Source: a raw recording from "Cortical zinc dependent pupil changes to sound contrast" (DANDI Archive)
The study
The authors play awake head-fixed mice background sounds of equal mean level but low or high contrast (narrow or wide spread of sound levels), image auditory cortex and film the pupil. They ask whether contrast affects pupil diameter and whether this depends on synaptic zinc, using the extracellular zinc chelator ZX1 and mice lacking the vesicular zinc transporter ZnT3.

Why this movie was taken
It is one trial of many, not chosen for its content. The mouse is a ZnT3 knockout male (AA0326, 48 days) after cortical ZX1 infusion. Two-photon imaging of right auditory cortex, 5 frames/s, 0 to 33.8 s; viral GCaMP6f (CaMKII promoter, mainly excitatory neurons) brightens as calcium rises with firing. Left: fluorescence. Right: dF/F against each pixel's 25th percentile, -9.6% (black) to +94.6% (white); field-wide mottling there can be depth shifts of the brain. Silence 0-4 s; random chords at high contrast (40-70 dB) 4-14 s, then low contrast (50-60 dB) 14-24 s; silence afterwards. Motion-corrected by the authors, smoothed over three frames, border cropped. Scale not recorded; orientation uncertain; eye not shown.

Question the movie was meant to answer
Does activity of auditory cortex neurons change with background sound or its contrast in this mouse, and if so in which cells and when?

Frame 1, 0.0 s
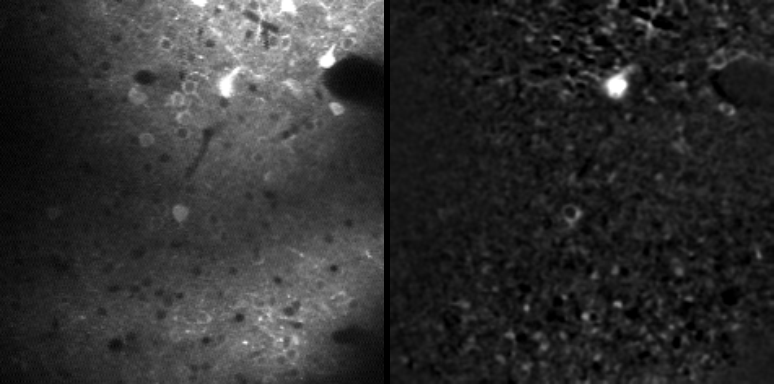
Excitatory neurons of auditory cortex fill this field, their GCaMP6f reporting calcium that enters mainly as they fire. Many are rings because the sensor sits in cytoplasm around a darker nucleus; a few very bright, filled somata probably carry more sensor or higher calcium. The glow between them is neuropil, fine dendrites and axons, and the large dark gaps and streaks are probably blood vessels, whose blood holds no sensor.

In other work, auditory cortical neurons adjust their gain to sound contrast (PMC3133688), and zinc co-released from glutamatergic terminals raises the gain of principal neurons there (PMC5876454). ZnT3 loads that zinc into vesicles, so this knockout should have almost none for ZX1 to bind. The trial asks whether the neurons follow sound onset, the contrast switch or offset; alone it cannot isolate zinc's role.

Now, in silence, activity is sparse. One filled neuron near the large vessel is far above its own baseline, calcium raised in its soma and more weakly in an attached process, probably a dendrite, so it has likely just fired spontaneously. A second cell in mid-field shows a faint rim with a tapered end; with edge-like speckle across the densely labelled areas, this fits a slightly displaced slice cutting that soma more widely, rather than a calcium rise. Most other somata sit near baseline.

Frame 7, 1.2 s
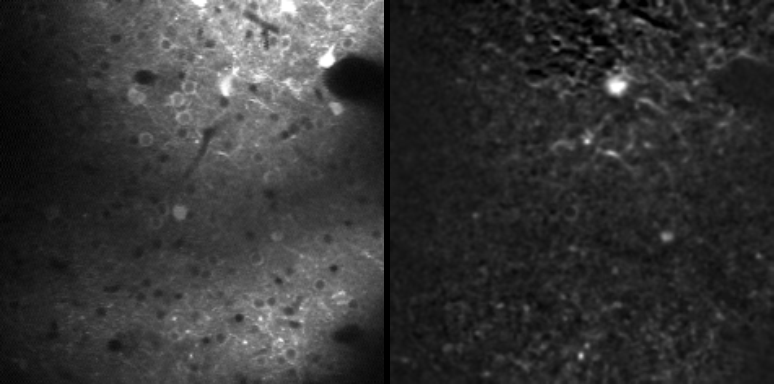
The brain begins to move slightly in depth during this silence, and some neurons seem to be active at the same time. From about 0.8 s, thin curved fibres, probably dendrites or axons, light up below the brightest neuron, and a small pale soma beyond them brightens steadily from the start. Vessels change outline and other ring-shaped cells come into view, so new tissue is entering the slice. Yet the fibres and the soma rise while the shift is still small, so calcium entry probably contributes to both. The movement may come from the awake mouse adjusting its posture.

The mid-field cell's ring fades as its soma loses its tapered end, as expected if the slice now cuts it nearer one pole.

The brightest neuron stays near the display limit until about 0.6 s, then weakens, and its process loses signal. Decaying calcium would do this, and so would the shift, so its spontaneous firing is likely to be ending but cannot be timed.

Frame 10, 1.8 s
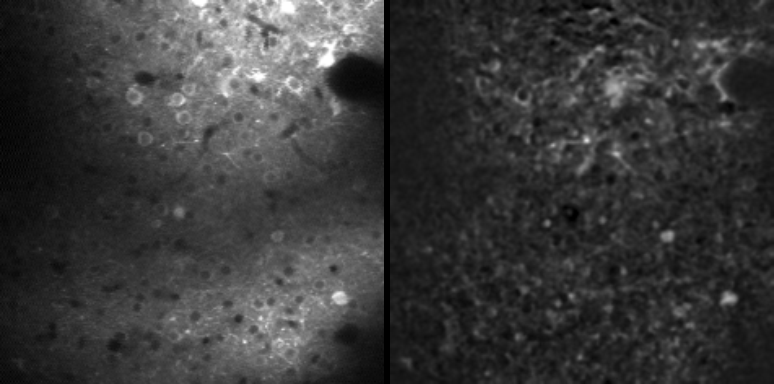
The imaged slice of cortex is still moving in depth during silence, and faster after 1.4 s, while calcium in some fine processes probably stays raised. The oblique vessel segment below the densely labelled area fades, one mid-field soma dims below its own baseline, and sharp cytoplasmic rings of other neurons come into view. The brighter rim along the large vessel fits sensor-filled tissue replacing part of its lumen. Constriction could do this too, but not the simultaneous swapping of cells far away. Animal movement is a likely cause, though it is not seen here.

The curved fibres and the pale soma hold or gain signal through this fast shift, although a plain change of slice should swap them as it swaps the vessels; spontaneous firing is a likely reason. The most active-looking neuron at the start loses its compact signal, leaving a diffuse patch; calcium decay and the soma leaving the slice probably both contribute. A neuron near the smaller vessel, on the far side of the field, brightens from 1.6 s as a filled soma, in step with the shift, so entering focus may be enough. Sound has not begun, so none of this is evoked by the chords.

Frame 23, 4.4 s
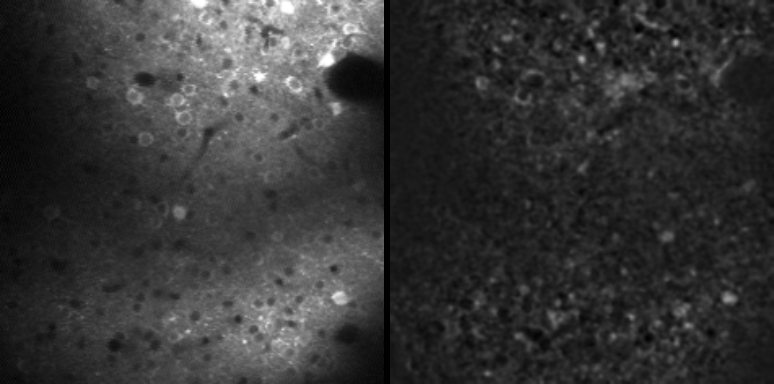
Spontaneous activity in a few fine fibres and one soma probably subsides as the slice of cortex drifts back toward its usual depth, and the first 0.4 s of high-contrast chords brings no clear onset response. The shift peaks at about 2.2 to 2.6 s, when another long process, probably a dendrite, appears beside a small vessel. The mid-field soma then recovers to its baseline and the oblique vessel segment returns by 3.6 s.

The fibres peak at about 2.8 s and are almost gone at 4.4 s, and the small pale soma peaks at about 3.6 s and roughly halves by 4.4 s. Because both held their signal through a large change of slice, falling calcium is likely, although the returning slice also contributes. The decline began in silence or as the chords began, and the diffuse brightness of the tissue is falling too, which could hide small responses.

The neuron near the smaller vessel stays above its baseline while the slice remains displaced to this side, and weakens only slightly as the slice returns, so focus can explain it without firing. The initially most active-looking neuron regains no compact signal. With GCaMP6f, a strong synchronous onset volley should probably already show, but weaker or later responses remain possible.

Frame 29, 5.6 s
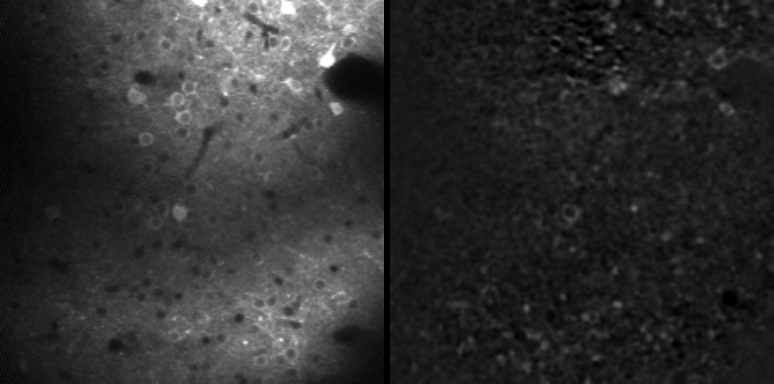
The imaged slice of cortex shifts in depth again during the high-contrast chords, quickly between 4.6 and 4.8 s and then more slowly. No population response to sound stands out. The neuron near the smaller vessel loses its filled soma and drops below its own baseline, too fast and too far for calcium decay alone, so its brightness since the early silence was probably mostly focus.

Other structures change with it. The mid-field soma gains a rim around its edge, as a wider cross-section would give, the branched vessel in the densely labelled area sharpens, and the rim along the large vessel gives way by 5.2 s to an outline around the bright soma there. Within the diffuse patch, a compact signal forms by 5.6 s; a cell may be firing or re-entering focus.

The chords might have prompted movement, but similar shifts occurred in silence, so this timing alone proves little.

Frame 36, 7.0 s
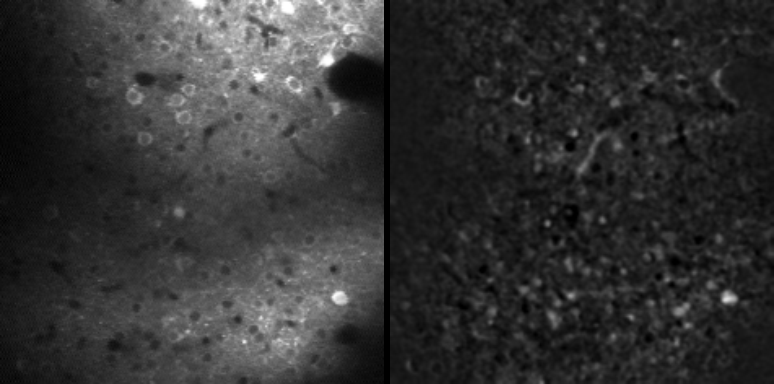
The imaged slice of cortex reverses its depth shift during the high-contrast chords, so most neurons change through focus rather than clear sound-driven firing. After little change until 6.0 s, the mid-field soma loses its rim and most of the field approaches baseline by 6.4 to 6.6 s. The shift then continues past that point: the soma dims below its baseline, sensor-filled tissue replaces the oblique vessel segment, and the rim along the large vessel returns. This is the combination seen during silence near 1.8 s, so the brain probably revisits a similar depth, perhaps as the animal moves. The curved fibres that were bright then do not return with it, so they probably owed much of their early signal to raised calcium.

The neuron near the smaller vessel reappears by 6.4 s and fills strongly by 7.0 s. Its loss with one direction of shift and return with the other supports focus as the main cause, though added firing remains possible. The compact signal in the diffuse patch fades as the slice moves, favouring refocusing there too. No synchronous response to the chords stands out, but this movement could hide modest ones.

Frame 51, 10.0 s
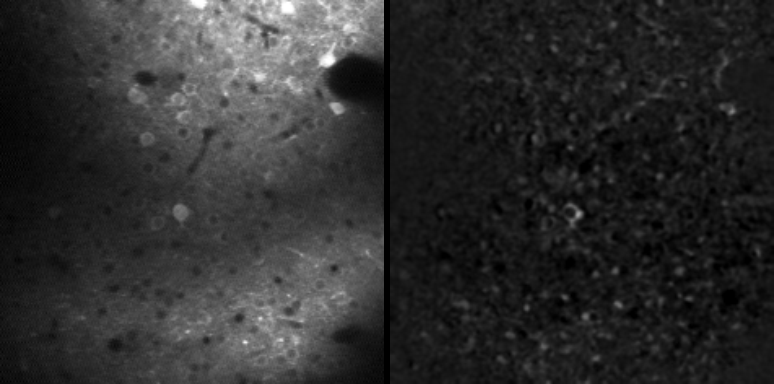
The imaged slice of auditory cortex holds its shifted depth, then swings the other way, again without clear sound-driven firing. The shift grows until about 7.6 s, persists through 8.4 s and partly relaxes by 9.0 s. At 9.6 s the far densely labelled area is near baseline while the mid-field still looks shifted, so the tissue may be moving unevenly or within the time averaged into a frame.

By 10.0 s the mid-field soma has gone from below baseline to a filled profile with a bright rim, the oblique vessel segment is back, and a soma beside the large vessel has filled in. The neuron near the smaller vessel stays bright to 9.0 s, weakens, then vanishes and falls below baseline. This repeats its loss near 5.6 s, strengthening the case for focus over firing.

The chords stay high contrast throughout, so no contrast switch explains the reversal; animal movement is the likelier cause, though unseen.

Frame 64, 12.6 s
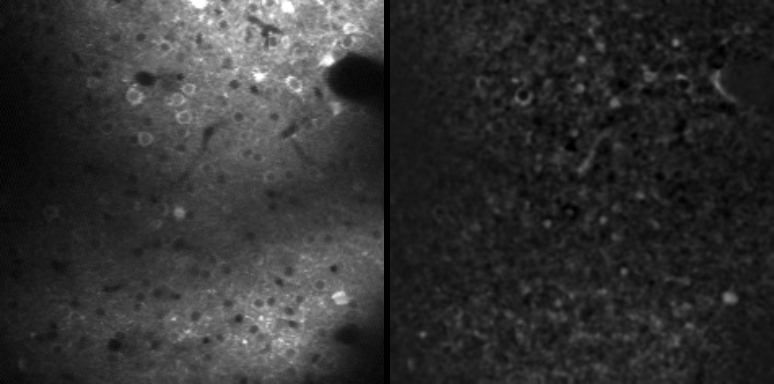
The imaged slice of auditory cortex completes another depth swing during the high-contrast chords, again without clear sound-driven firing. At 10.4 s the middle of the field is near baseline between two strongly shifted bands with straight edges. This fits brief movement during the line-by-line scan, which may also explain the similar pattern at 9.6 s.

The shift holds to 11.2 s, with the mid-field soma still rimmed, then relaxes to near baseline by 11.8 s and passes to the other side. From 10.4 to 11.4 s the slice closely resembles the one at the start of the trial, yet the neuron that was brightest then is only about half as bright or less. Its calcium was therefore very probably raised at the start, most simply by spontaneous firing. By 12.6 s the mid-field soma falls below its baseline, sensor-filled tissue replaces the oblique vessel segment, and the large vessel's rim returns. The neuron near the smaller vessel reappears at 12.2 s and fills further, its third appearance with this combination, so focus explains it better than firing.

A faint, diffuse rise across the densely labelled area around that neuron could be neuropil activity, but it coincides with the shift.

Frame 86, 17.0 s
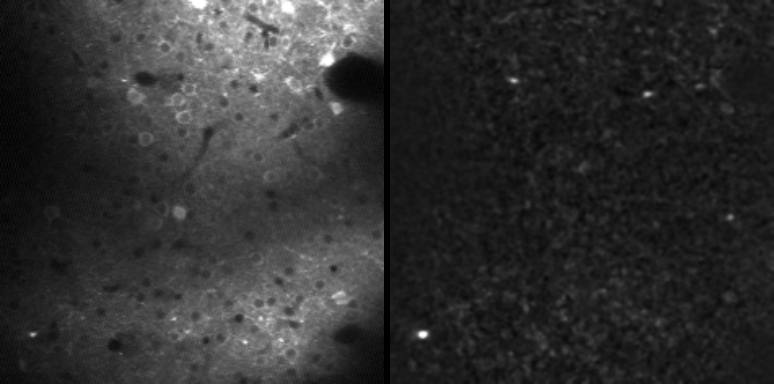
Tiny structures within the auditory cortex tissue, rather than the population of somata, give the best hint of real calcium activity since the early silence. A compact spot much smaller than a cell body, far from the large vessel, is barely visible at 12.6 s, steps up between 14.0 and 14.4 s and again from 15.4 to 16.2 s, and is still strong at 17.0 s. It keeps its signal as depth swings repeatedly, and it is several times brighter now than when much the same slice was sampled earlier, so sustained calcium in a dendritic segment or bouton is likely, though slow drift could also bring in a bright process. Its rise began before the contrast switch, so low contrast did not start it; the step just after the switch is one of several. A second spot, beside a round vessel, is bright from 14.0 s but dims between 14.8 and 15.4 s, and two others appear by 16.2 s, during a shift; these may be refocusing.

Depth shifts still dominate the somata: the mid-field soma goes from below baseline at 13.4 s to rimmed at 16.2 s. The neuron near the smaller vessel stays raised at 14.0 to 14.8 s despite that soma's faint rim, so some firing is possible there, but it largely disappears by 16.2 s. No population response marks the switch.

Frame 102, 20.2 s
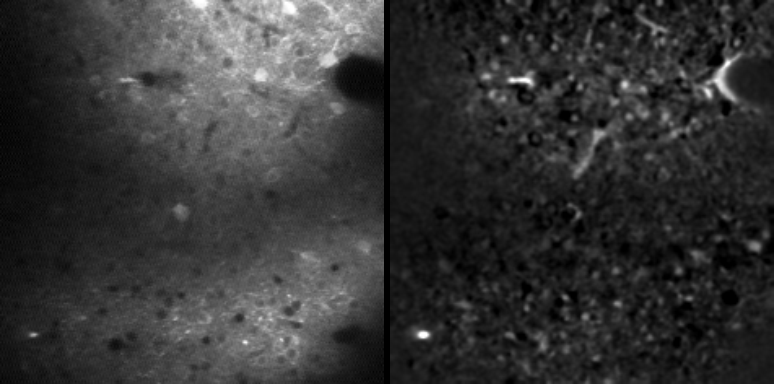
The imaged slice of auditory cortex rests near its usual depth until 18.0 s, then shifts one way and, by 19.6 s, the other; no population response to low contrast stands out. The mid-field soma goes from below baseline at 18.6 to 19.2 s to rimmed at 19.6 s. By 20.2 s many ring-shaped neurons and the branched vessel are lost, and the oblique vessel segment has filled in while that soma stays rimmed. This new combination suggests a larger excursion, or fast movement within the averaged time.

The neuron near the smaller vessel brightens by 18.0 s, while the field is otherwise almost flat, but it is about as bright whenever the slice lies this way, so focus is enough to explain it.

Three of the tiny spots fade and return with the shifts, and the one by the round vessel becomes an elongated process, favouring focus. Only the spot far from the large vessel persists throughout, dimming and recovering by about a third, still consistent with sustained calcium, perhaps in a process running through depth.

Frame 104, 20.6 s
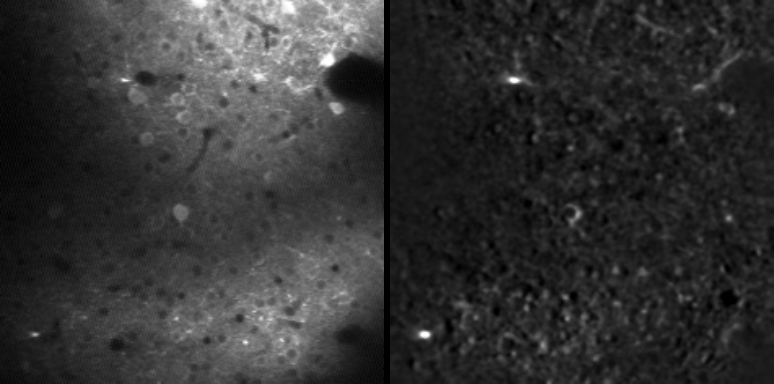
The imaged slice of auditory cortex snaps back from its large excursion in about 0.4 s, with no sign of a response to the ongoing low-contrast chords. The oblique vessel segment regains its dark, sensor-free lumen, the lost ring-shaped neurons and branched vessel return, and the broad bright rim of the large vessel shrinks to a thin line. Cells and vessels recovering together point to movement, and frame averaging may make the return look slower than it was.

The return is incomplete: the mid-field soma keeps its crescent rim, and the site of the neuron near the smaller vessel stays below baseline, the pairing seen in earlier swings to this side.

The process beside the round vessel contracts from an elongated bar to a compact spot, probably because the slice now cuts it differently. It stays bright while nearby tissue is near baseline, so raised calcium there remains possible. The spot far from the large vessel loses only about a fifth of its brightness, still compatible with sustained calcium in a structure moved slightly out of focus.

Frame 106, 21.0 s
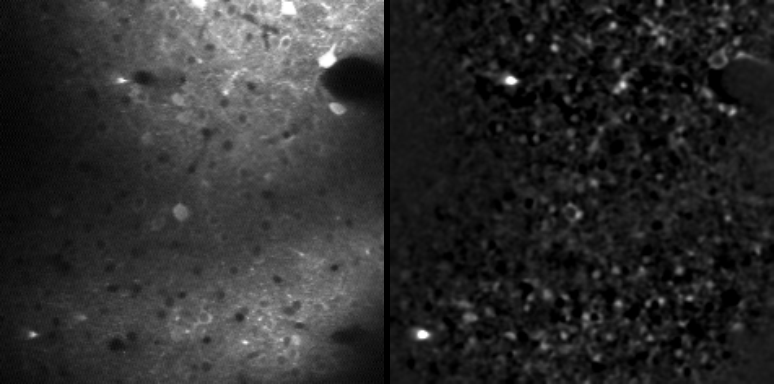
The imaged slice of auditory cortex leaves its usual depth again, mostly between 20.8 and 21.0 s, and the ongoing low-contrast chords still bring no clear population response. The pale neurons beside the round vessel fade, a dark extension lengthens that vessel, and the oblique vessel segment partly fills in. The bright soma at the large vessel gains a tapering process, probably a dendrite, while its surround rises as an outline, as a wider cross-section would give. This partly resembles the excursion near 20.2 s, but the branched vessel remains visible, so the shift is probably smaller or only beginning.

A small cluster between the round and large vessels appears at 20.8 s and strengthens by 21.0 s. It lies where the brightest neuron sat at the start, and an elongated process emerges there, so part of that cell is probably refocusing rather than firing.

The spot far from the large vessel brightens by about half through this shift, to its strongest level so far. Added calcium or better focus would do this, and the simultaneous movement cannot separate them. The neuron near the smaller vessel remains below baseline.

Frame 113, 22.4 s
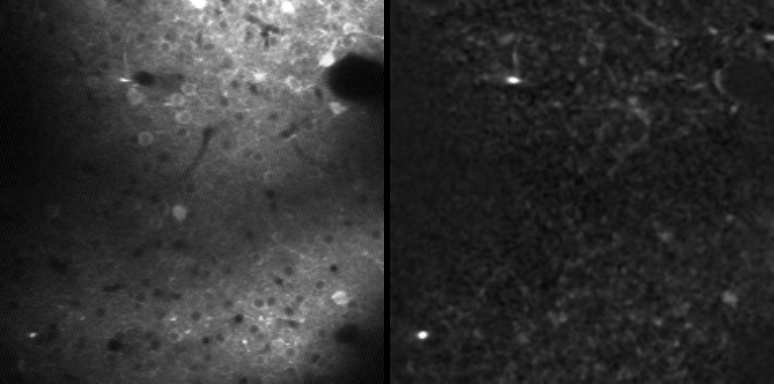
The imaged slice of auditory cortex returns toward its usual depth, still without a clear population response to the low-contrast chords. It holds its shift to about 21.4 s. Mid-field then relaxes first, partly reverses by 22.0 s as the soma there regains its rim, and recovers quickly between 22.2 and 22.4 s. Together, the oblique vessel segment regains its dark lumen, pale neurons beside the round vessel return as rings, and the bright soma at the large vessel loses its tapering process.

The small cluster between those vessels disappears with this return, supporting refocusing. Thin curved fibres, probably dendrites or axons, appear at 22.4 s, along mostly different paths from those of the early silence. Other slices resembling this one do not show them, so a brief calcium event is possible, but the fast movement could also sweep them through focus. The neuron near the smaller vessel becomes visible again, only modestly above its baseline, as in earlier swings.

The spot far from the large vessel dims gradually but stays bright, still compatible with sustained calcium. The process by the round vessel also stays bright and gains a thin perpendicular branch, so it is probably a neurite cut differently by the slice.

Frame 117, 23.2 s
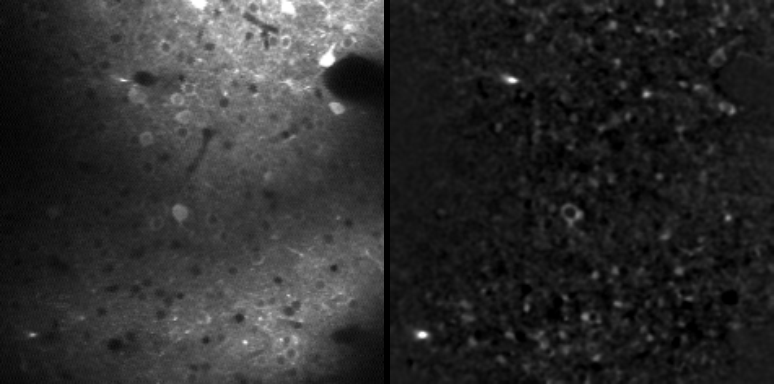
The imaged slice of auditory cortex crosses its usual depth to the opposite side, still without a clear population response to the low-contrast chords. At 22.6 to 22.8 s, only the densely labelled area around the large vessel departs strongly from baseline, with that vessel's rim bright. By 23.0 s it is near baseline, while the mid-field soma is rimmed and the neuron near the smaller vessel is below its own baseline. By 23.2 s the bright soma at the large vessel regains its tapering process. Because the field was scanned line by line, brief movement fits this staggering, though uneven tissue motion could contribute.

The curved fibres fade by 22.8 s; a brief calcium event would last about this long, but so would a quick passage through focus. A compact spot between the round and large vessels appears at 22.8 s, peaks at 23.0 s while its surroundings are near baseline, then weakens. A brief calcium event in a neurite is plausible, but a fibre crossing the slice could look alike. The small pale soma that was bright in the early silence is rising again, though the slice now lies on the other side, so renewed firing is plausible there.

The process beside the round vessel loses its perpendicular branch, while the spot far from the large vessel remains bright, still consistent with sustained calcium.

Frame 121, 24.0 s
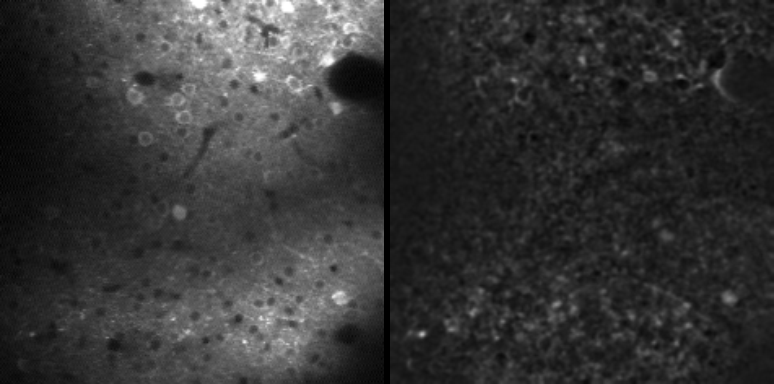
The auditory cortex tissue starts to brighten diffusely across the field as the low-contrast chords end. The rise appears between 23.8 and 24.0 s, and since each frame blends with its neighbours it could begin at the offset itself. The slice is meanwhile returning through its usual depth to the other side: the mid-field soma's rim fades, the large vessel's rim returns, its neighbouring bright soma loses its tapering process, and the neuron near the smaller vessel reappears. By 24.0 s the tissue is already about 3% brighter than when similar slices were sampled earlier, so part of the glow is probably calcium in the neuropil, a population response just beginning.

The spot far from the large vessel falls steeply from about 23.6 s and has lost roughly half its signal by 24.0 s, as the process beside the round vessel fades. Similar slices earlier showed the spot bright, so falling calcium explains its loss better than focus. Its fall starts before the sound stops, so offset did not cause it.

The small pale soma beyond the mid-field soma, bright in the early silence, peaks at about 23.6 s and weakens by 24.0 s. It has now been bright on both sides of the usual depth and faint at both in between, so it has probably fired again.

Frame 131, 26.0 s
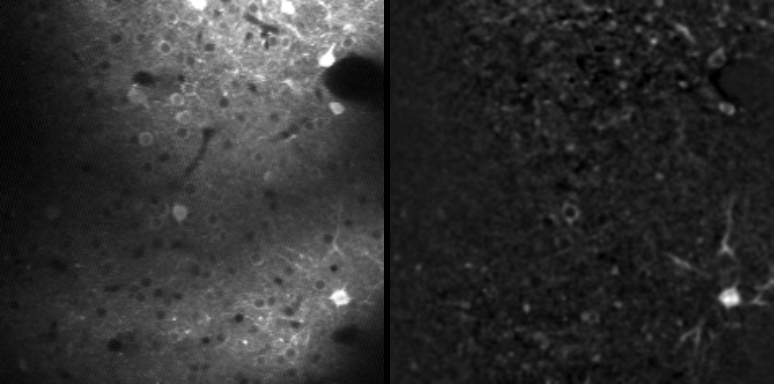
The auditory cortex shows a brief, widespread response as the sound ends, and then one excitatory neuron fires strongly. Diffuse signal rises across nearly the whole field, peaks at about 24.2 to 24.4 s, roughly 6% above its usual level, and fades by about 26 s. It is about 4% brighter than when matching slices were sampled before, so depth alone does not explain it. No group of somata stands out sharply, so it is probably weak calcium entry spread through neuropil and many cells, as an offset response. In other work many auditory cortex neurons respond to sound termination (PMC9525174, PMC8673837). The movement that accompanied its start means arousal or posture could contribute.

The cell near the smaller vessel gives the strongest single-cell event so far. It brightens modestly at 24.2 to 24.8 s, as it always does with this slice, and is near baseline at 25.4 s. It is then faintly raised at 25.6 s and very bright by 26.0 s. Processes pointing toward it light up on several sides, some branching. They are probably its own dendrites, seen in pieces where they cross the slice. A burst of spikes spreading back into the dendrites, with calcium entering through voltage-gated channels, would explain this joint rise.

Focus alone fits poorly, because the slice is passing to the side where this neuron previously fell below baseline. Its delay of about 1.6 s and single occurrence fit spontaneous firing, though a late offset effect cannot be excluded.

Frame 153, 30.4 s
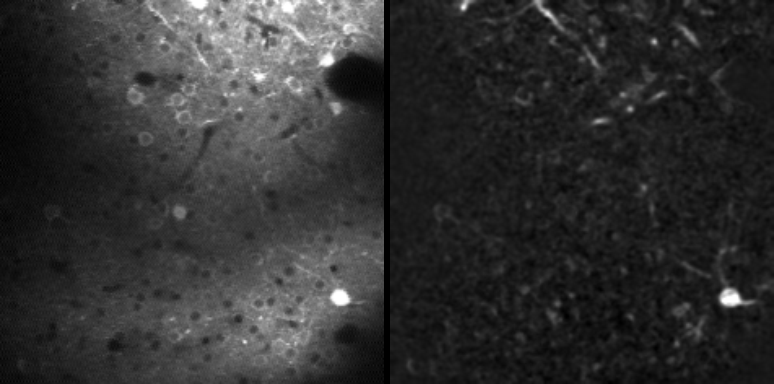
The excitatory neuron near the smaller vessel keeps its calcium high for over 4 s of silence, so it probably fires repeatedly rather than in one burst. In other work virally expressed GCaMP6f falls by half in about 0.35 s after a response (PMC4177405), yet this soma stays intensely bright through 30.4 s. Its signal is at the display limit, so individual bursts cannot be separated; impaired calcium clearance is another possibility.

Its dendrites follow a briefer course. They peak at about 26.6 s, halve by about 27.2 s, are nearly gone by 28.0 s, and light again by 30.4 s. The slice at 30.4 s closely matches that at 28.4 to 28.6 s, when they were dark, so the return is probably a new calcium event, perhaps a stronger burst invading the dendrites.

Several long neurites in the densely labelled area behave the same way: they flash at about 26.8 s, disappear, and flash again at 30.2 to 30.4 s, although the slice lies at different depths on the two occasions. Focus therefore explains them poorly, and they probably fire or receive strong input together with this neuron's dendrites; whether they belong to one cell, several coupled cells or incoming axons cannot be told. Other somata show no comparable sustained rise.

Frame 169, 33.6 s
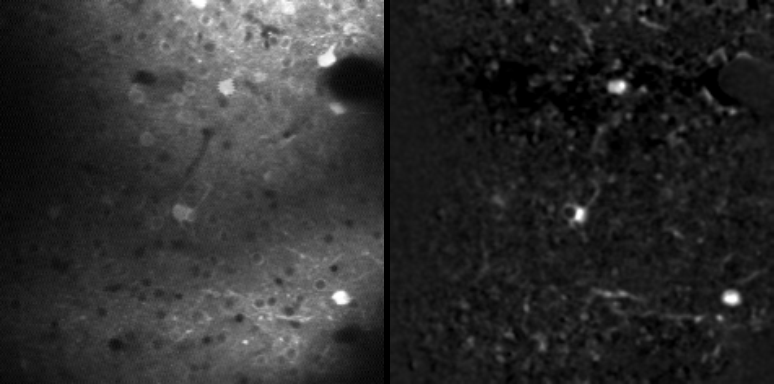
The excitatory neuron near the smaller vessel still holds high calcium almost 8 s after its rise began, most simply because it keeps firing. Its dendrites reach a second, weaker peak at about 30.6 s, together with the neurites of the densely labelled area, and both fade by about 31.2 to 31.4 s. Their joint rise and decay within a second fits a shared calcium event. At 31.4 to 32.0 s the surrounding tissue sits almost flat at its baseline depth, yet the soma remains intensely bright, so focus cannot explain it. The soma dims at 33.0 to 33.2 s and recovers by 33.6 s, in step with a shift that begins then, so this is probably focus rather than slower firing.

Between 33.0 and 33.6 s the tissue jolts to a different depth, probably as the animal moves. A soma appears between the round and large vessels, at the site of the neuron that was brightest at the start, as nearby ring-shaped neurons fade. A second neuron with a thin process comes into view against the mid-field soma, and neurites emerge near the smaller vessel. Serrated soma edges and a dark band fit movement during scanning, so these need not be firing, but similar slices earlier did not show them, so some calcium rise cannot be excluded.

With sound long off, one neuron's sustained activity stands out.

